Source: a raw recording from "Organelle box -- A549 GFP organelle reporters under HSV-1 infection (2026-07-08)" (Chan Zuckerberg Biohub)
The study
Live A549 human lung adenocarcinoma cells, each well carrying one GFP organelle marker, are left uninfected or infected with mCherry-tagged herpes simplex virus 1 (MOI 3) and imaged on a spinning-disk confocal every 3 h.

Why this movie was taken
It is one uninfected control field in a collection comparing organelles with and without infection; it was not chosen for what it shows. Four panels show the same field. Top left: GFP-TOMM20, mitochondrial outer membrane, maximum projection that may not span the whole cell depth. Top right: label-free phase, one plane, reconstructed from brightfield. Bottom left: viral mCherry channel, one plane; no virus was added to this well. Bottom right: Hoechst (DNA), one plane. Seven frames, at 0, 3, 6, 9, 12, 15 and 18 h after virus was added to the infected wells; 0.351 µm per pixel. Fluorescence has fixed contrast and gamma 0.7, and the brightest parts can saturate. Bleaching, drift and focus are uncorrected. Cells can move, divide or detach unseen between frames, and fields of one well may overlap.

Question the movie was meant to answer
Without virus, what do the mitochondria, nuclei and cell layer look like over 18 h, and what, if anything, changes?

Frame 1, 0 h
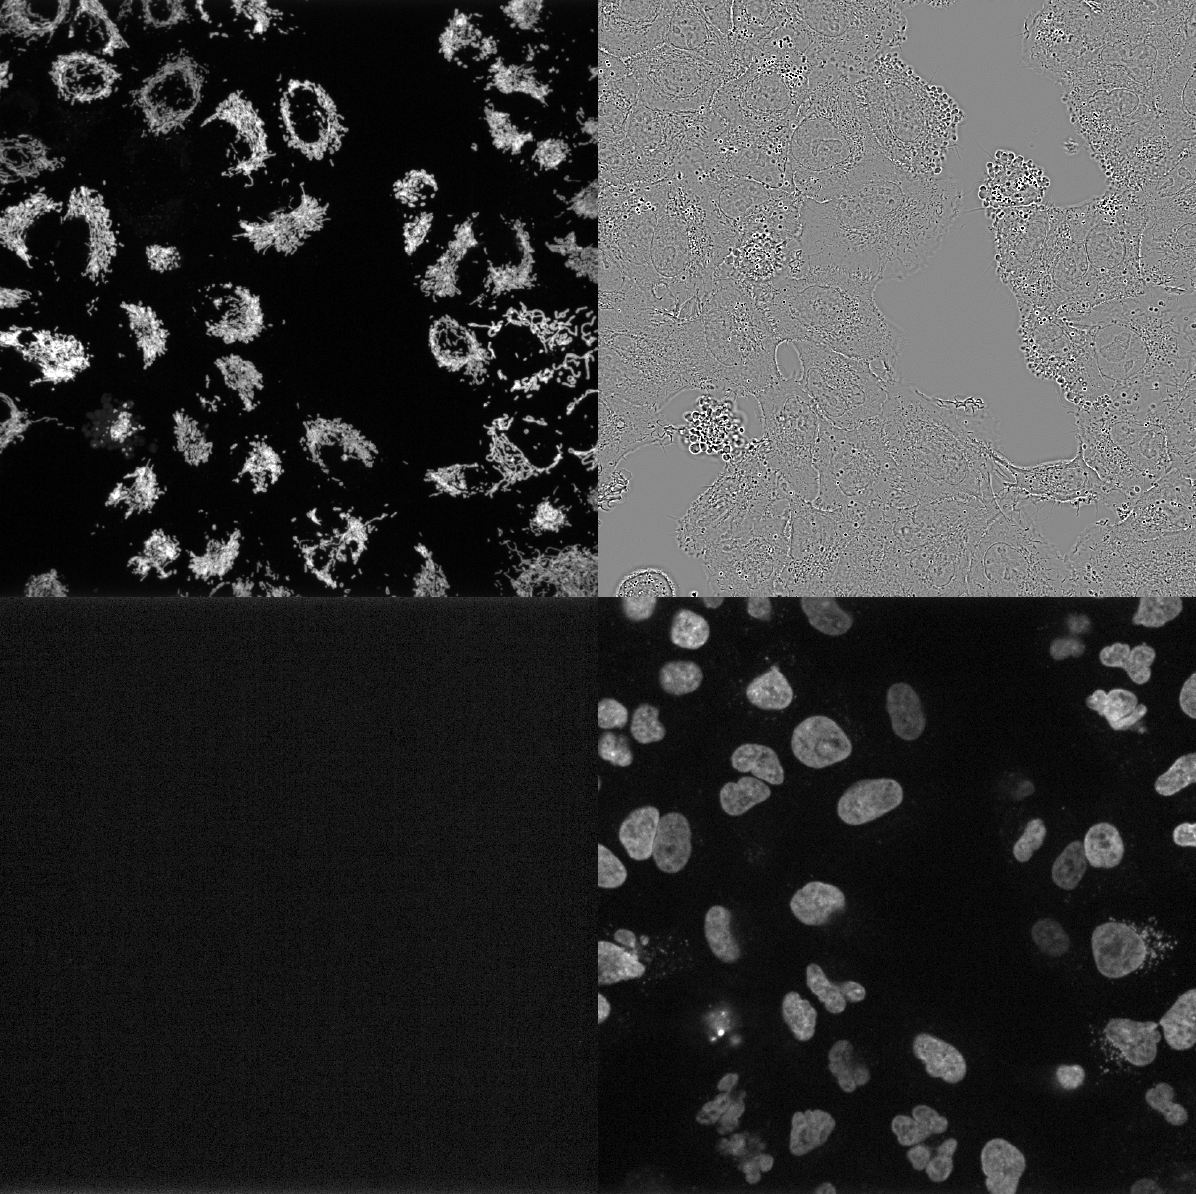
These A549 cells are lung epithelial cancer cells growing as a spread, incomplete sheet, with about 13% of the field cell-free. TOMM20, part of the import complex that admits nuclear-encoded proteins, outlines a mitochondrial network normally shaped by fusion, fission and transport along microtubules. In the infected wells HSV-1 would challenge this organization; here, cells without virus show what time, crowding and imaging do alone. The featureless viral channel gives the expected baseline.

Most cells gather their mitochondria beside or around the nucleus, in crescents and rings of short, packed tubules, leaving the thin periphery sparsely supplied. A few neighbours instead extend long, thick tubules, so network shape already differs between cells. Some of these also have Hoechst-positive specks in the cytoplasm, possibly mitochondrial DNA nucleoids, though dye in lysosomes or debris could look similar.

The culture is not uniformly healthy. Many nuclei are smooth ovals, but several are lobed or clustered, perhaps from earlier faulty divisions or nuclear deformation. One strongly blebbed cell beside a small gap has clumped mitochondria and compact, bright DNA fragments, consistent with apoptosis. Vesicles or blebs crowd cells bordering the larger gap, and two of these, on its right flank, have short, beaded mitochondria. A vesicle-packed body within the sheet has a compact mitochondrial cluster but no nucleus in the DNA plane. Uninfected therefore does not mean unstressed.

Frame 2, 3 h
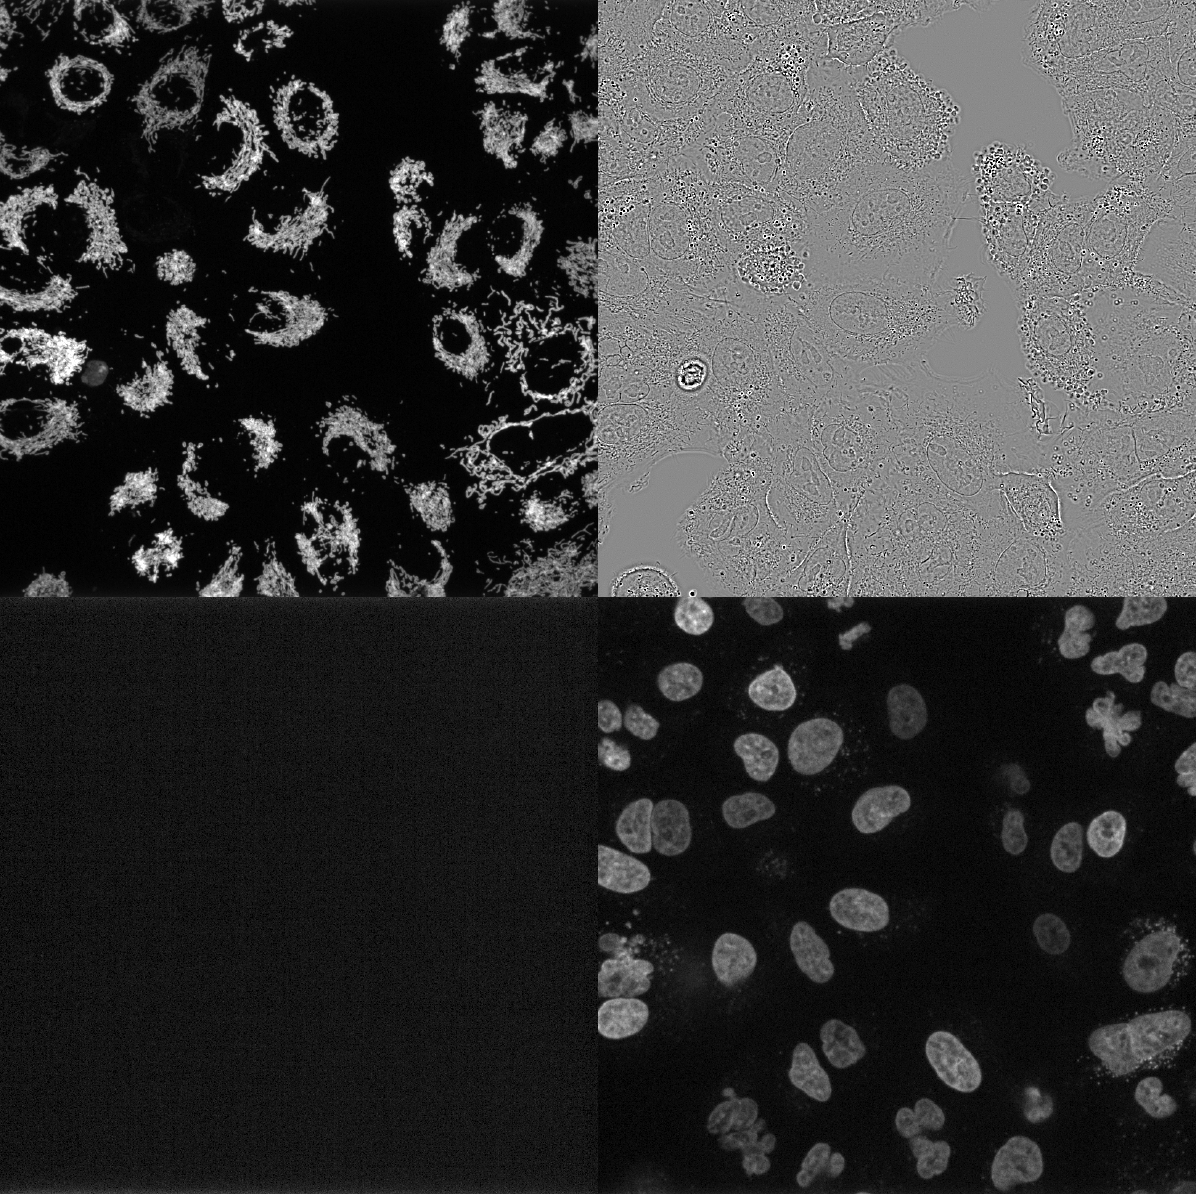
The sheet is rearranging as cells spread and crawl into free space: those on the large gap's left flank extend thin lamellae into it, and nuclei there shift the same way. In the best-followed migrating cell, the packed mitochondria travel with the nucleus and lie on its gap-facing side, probably because both are coupled to the moving cytoskeleton.

Near the upper edge, one cell has a compact DNA bar with TOMM20-positive mitochondria spread around it, most likely a metaphase plate, so proliferation continues.

The apoptotic-looking cell has lost its blebs and fragmented DNA from view. A small rounded body with dim, diffuse TOMM20 now lies nearby, perhaps its remnant; detachment or clearance would both fit.

The cells with long, thick tubules keep them, so this is a lasting cell state rather than a brief fluctuation. One such network encloses two adjoining nuclei, suggesting a binucleate cell. Their cytoplasmic Hoechst specks persist too, still without proof that they are mitochondrial DNA.

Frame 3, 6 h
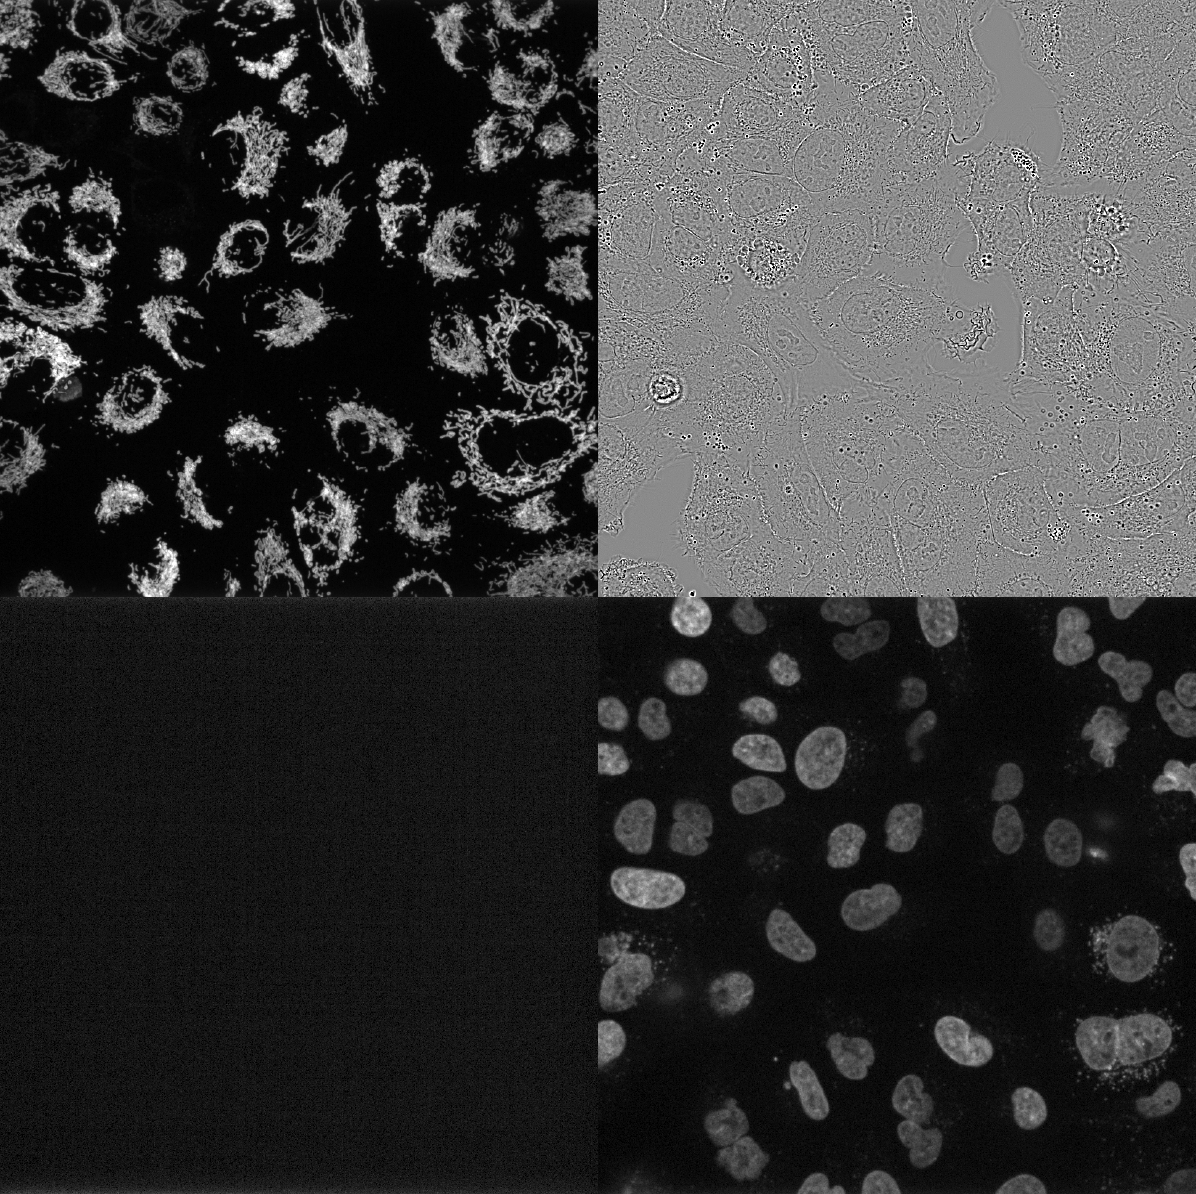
Division is now adding cells across the sheet while the cells close their gaps. Where the metaphase-like plate lay near the upper edge, two nuclei now sit side by side, supporting that reading. Nearer the centre, two smaller nuclei have replaced one large oval, and the same exchange has happened in at least three other cells: one at the upper left, one on the left and the vesicle-fringed cell on the gap's upper left flank. Each new nucleus has its own small mitochondrial ring, crescent or cluster, so these cells probably divided unseen and both daughters inherited mitochondria.

Right of the large gap, one of two neighbouring cells has been replaced by two adjoining rounded, blebbing bodies. Its dense TOMM20 crescent has broken into faint, short pieces, and its smooth nucleus has given way to one small bright piece of DNA and a blurred signal. Late division with both daughters still rounded and partly out of the DNA plane would explain this; apoptosis would also give blebs and compact DNA, and one frame cannot separate them.

Cells around the gap have advanced and narrowed it, nearly splitting it in two; cell-free area is down to about 3% of the field. The thick-tubule networks have drawn into rounder rings around their nuclei, and the sharper boundary between paired nuclei strengthens the binucleate interpretation.

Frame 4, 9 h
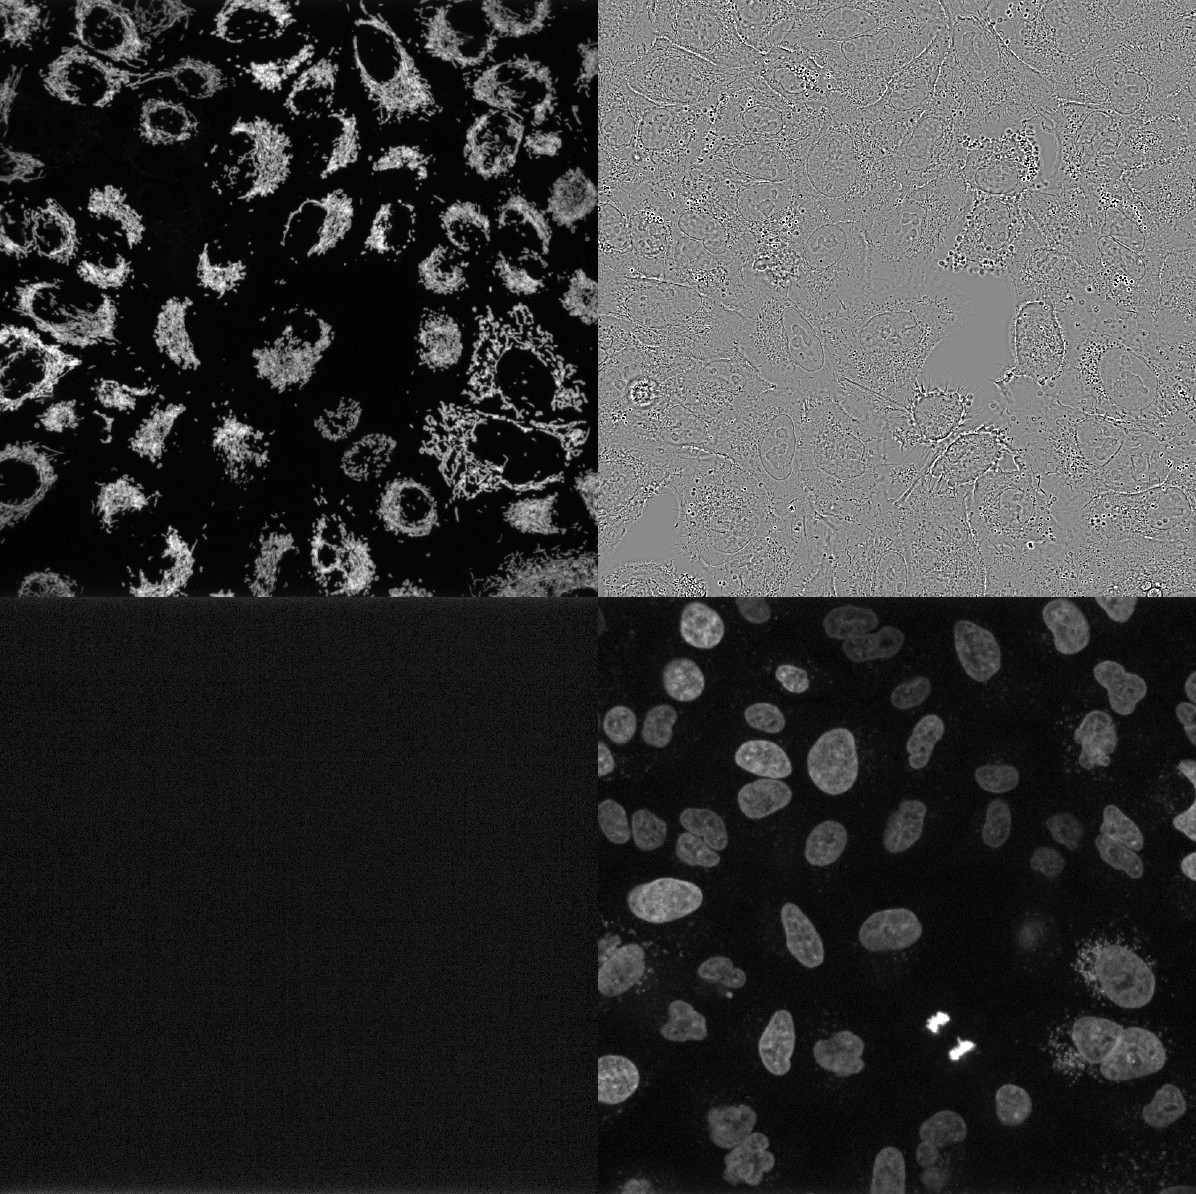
Proliferation now dominates this interval. Below the gap, one cell is in late anaphase or telophase: two compact, very bright chromatin masses about 13 µm apart have replaced its oval nucleus, and its daughters are still rounded, tethered by what are probably retraction fibres. Each daughter holds a separate set of short, dispersed mitochondria instead of the former perinuclear crescent. In other dividing cells, Drp1-driven fission and release from microtubules help share mitochondria evenly [PMC8595210].

Right of the gap, the two rounded, blebbing bodies have given way to two flat, adjoining nuclei, each with mitochondria, as expected of daughters respreading after division. The neighbouring nucleus has also been replaced by two smaller ones, and a nucleus at the left edge by a smaller pair, suggesting two more divisions.

Cells have nearly closed the upper part of the gap, leaving a sliver, but its lower pocket is no smaller than at 6 h, probably because cells around it have rounded. On the pocket's right flank, one cell has contracted and its DNA is blurred, perhaps rounding for mitosis or detaching. The thick-tubule networks have spread outward again, so their 6 h compaction was reversible.

The vesicle-packed body without a visible nucleus has lost its compact TOMM20 cluster while its granular outline remains. Degeneration of a dying cell or cell fragment would fit, as would its mitochondria leaving the imaged depth.

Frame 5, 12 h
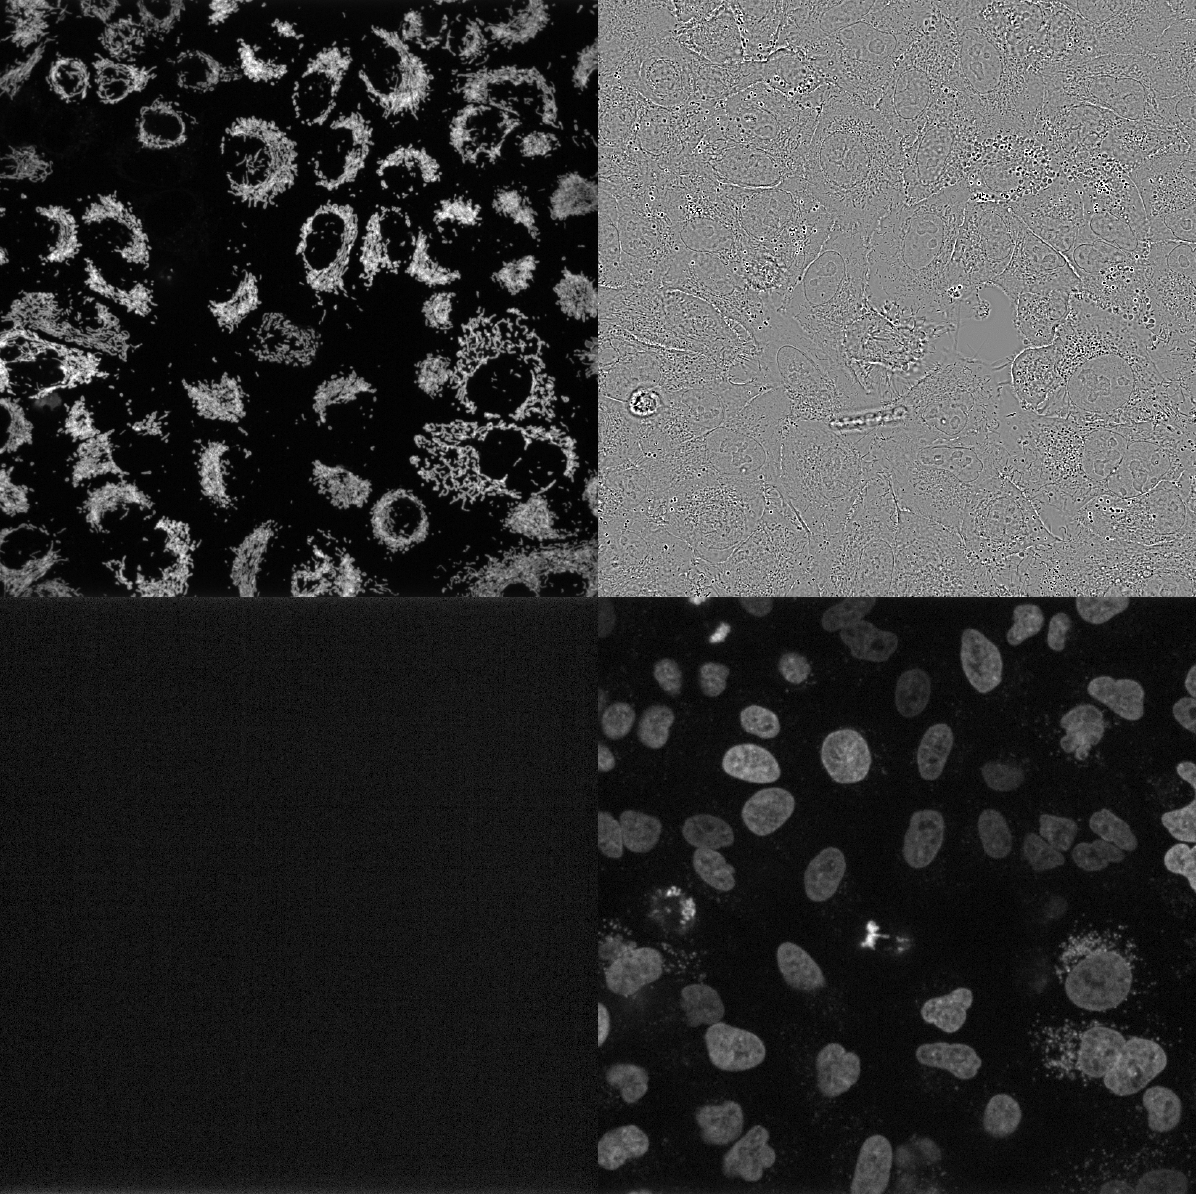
Proliferation continues, with at least three cells now in mitosis. The daughters of the 9 h anaphase have flattened, reformed nuclei and regathered mitochondria into perinuclear clusters, so nuclear rebuilding and mitochondrial clustering took under 3 h.

The large central cell has entered mitosis: its border has drawn in and its mitochondria have dispersed into separate short tubules. Its DNA is a compact bright mass with a thread pointing toward a fainter group about 10 µm away, so some chromosomes may be unaligned; anaphase with a bridge and the second set partly out of plane would look similar. The cell at the upper left is probably in anaphase or telophase rather than metaphase: its chromatin bar faces a second bright mass at the field edge at least 14 µm away, spaced much like the 9 h pair, and each has its own mitochondria. Farther down the left side, a large nucleus has become a ring of bright clumps within a spread mitochondrial network; prometaphase fits better than apoptosis because the cell is not blebbing, though its chromosomes may be poorly aligned.

Near the top, two pairs of smaller nuclei replace single ones. The contracted cell right of the gap has probably divided, leaving two mitochondrial clusters with blurred DNA. Neighbours keep closing the gaps, now down to one small pocket, while the thick-tubule networks persist.

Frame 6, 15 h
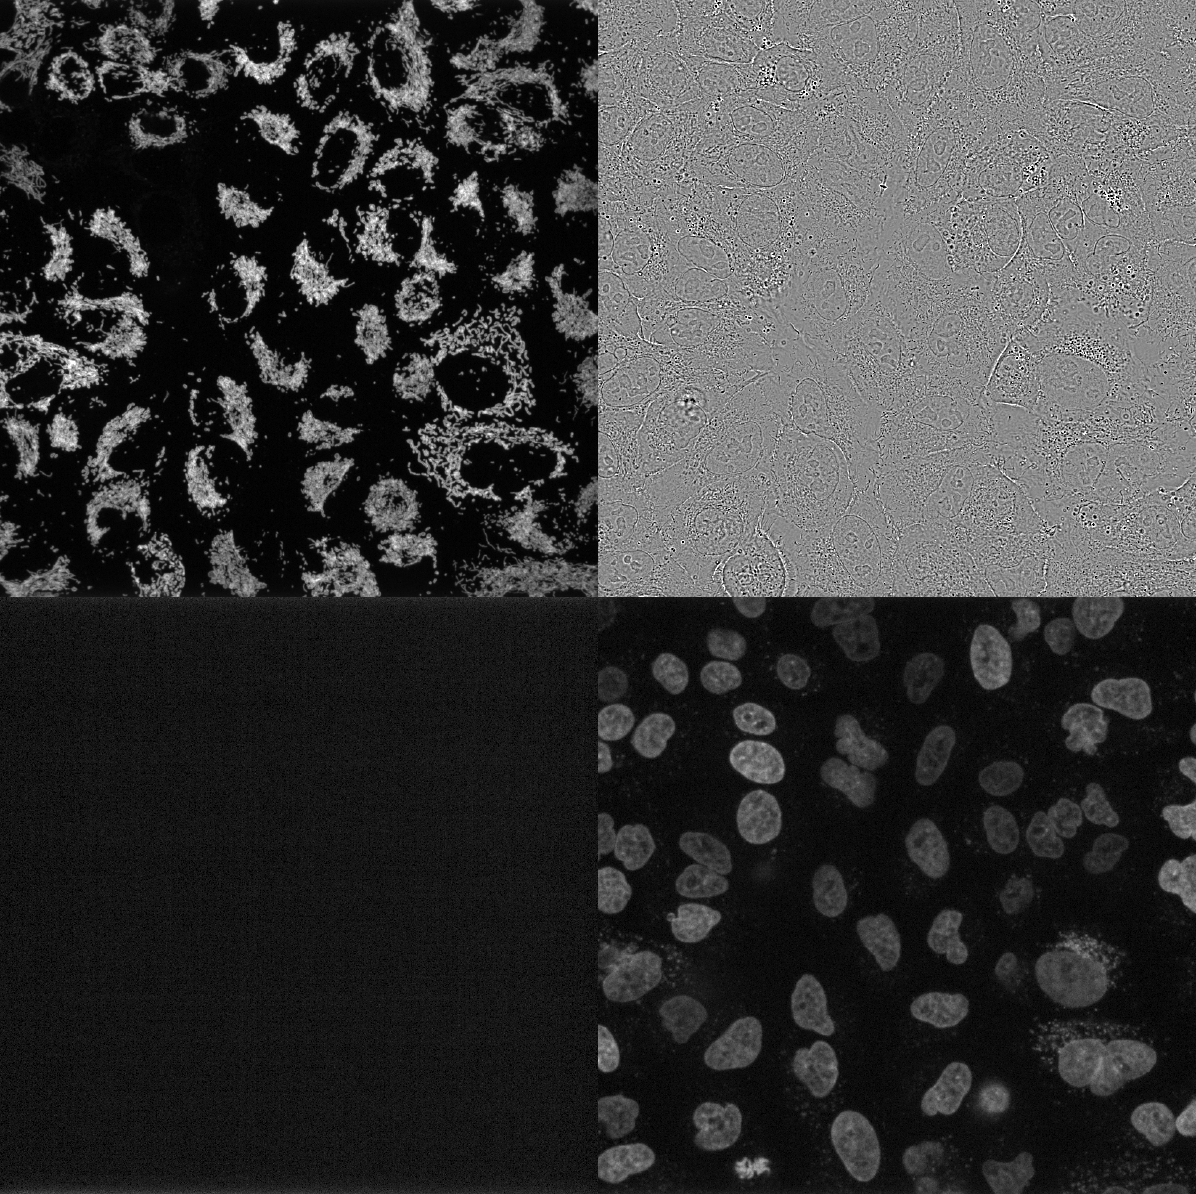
The sheet is turning completed divisions into coverage. The large central cell has left two interphase nuclei, each with a mitochondrial crescent; one daughter has spread into the former gap, whose last pocket is gone. Right of it, one of the blurred DNA masses has sharpened into a nucleus ringed by mitochondria, supporting division rather than detachment.

The left-side cell with ringed, clumped chromatin probably also divided, as an additional nucleus now lies by its left neighbours, although one could have entered across the field edge. The nucleus left in its place has a small attached DNA bud, as can follow when unaligned chromosomes are missegregated [PMC9101661]. It covers about 60% of the parent nucleus's area and holds about 40% of its in-plane Hoechst signal, which favours division over slippage. Farther up, two lobed nuclei and two mitochondrial clusters replace one large round nucleus, another division missed between frames.

At the lower edge a cell has entered mitosis, its chromosomes condensed, border rounded and mitochondria separate.

Some cells right of centre have beaded or ring-shaped mitochondria. The clearest two are the vesicle-rich cells that already had them at 0 h, so this is a lasting difference between cells, possibly mild stress, rather than a change across the sheet. The thick-tubule networks persist.

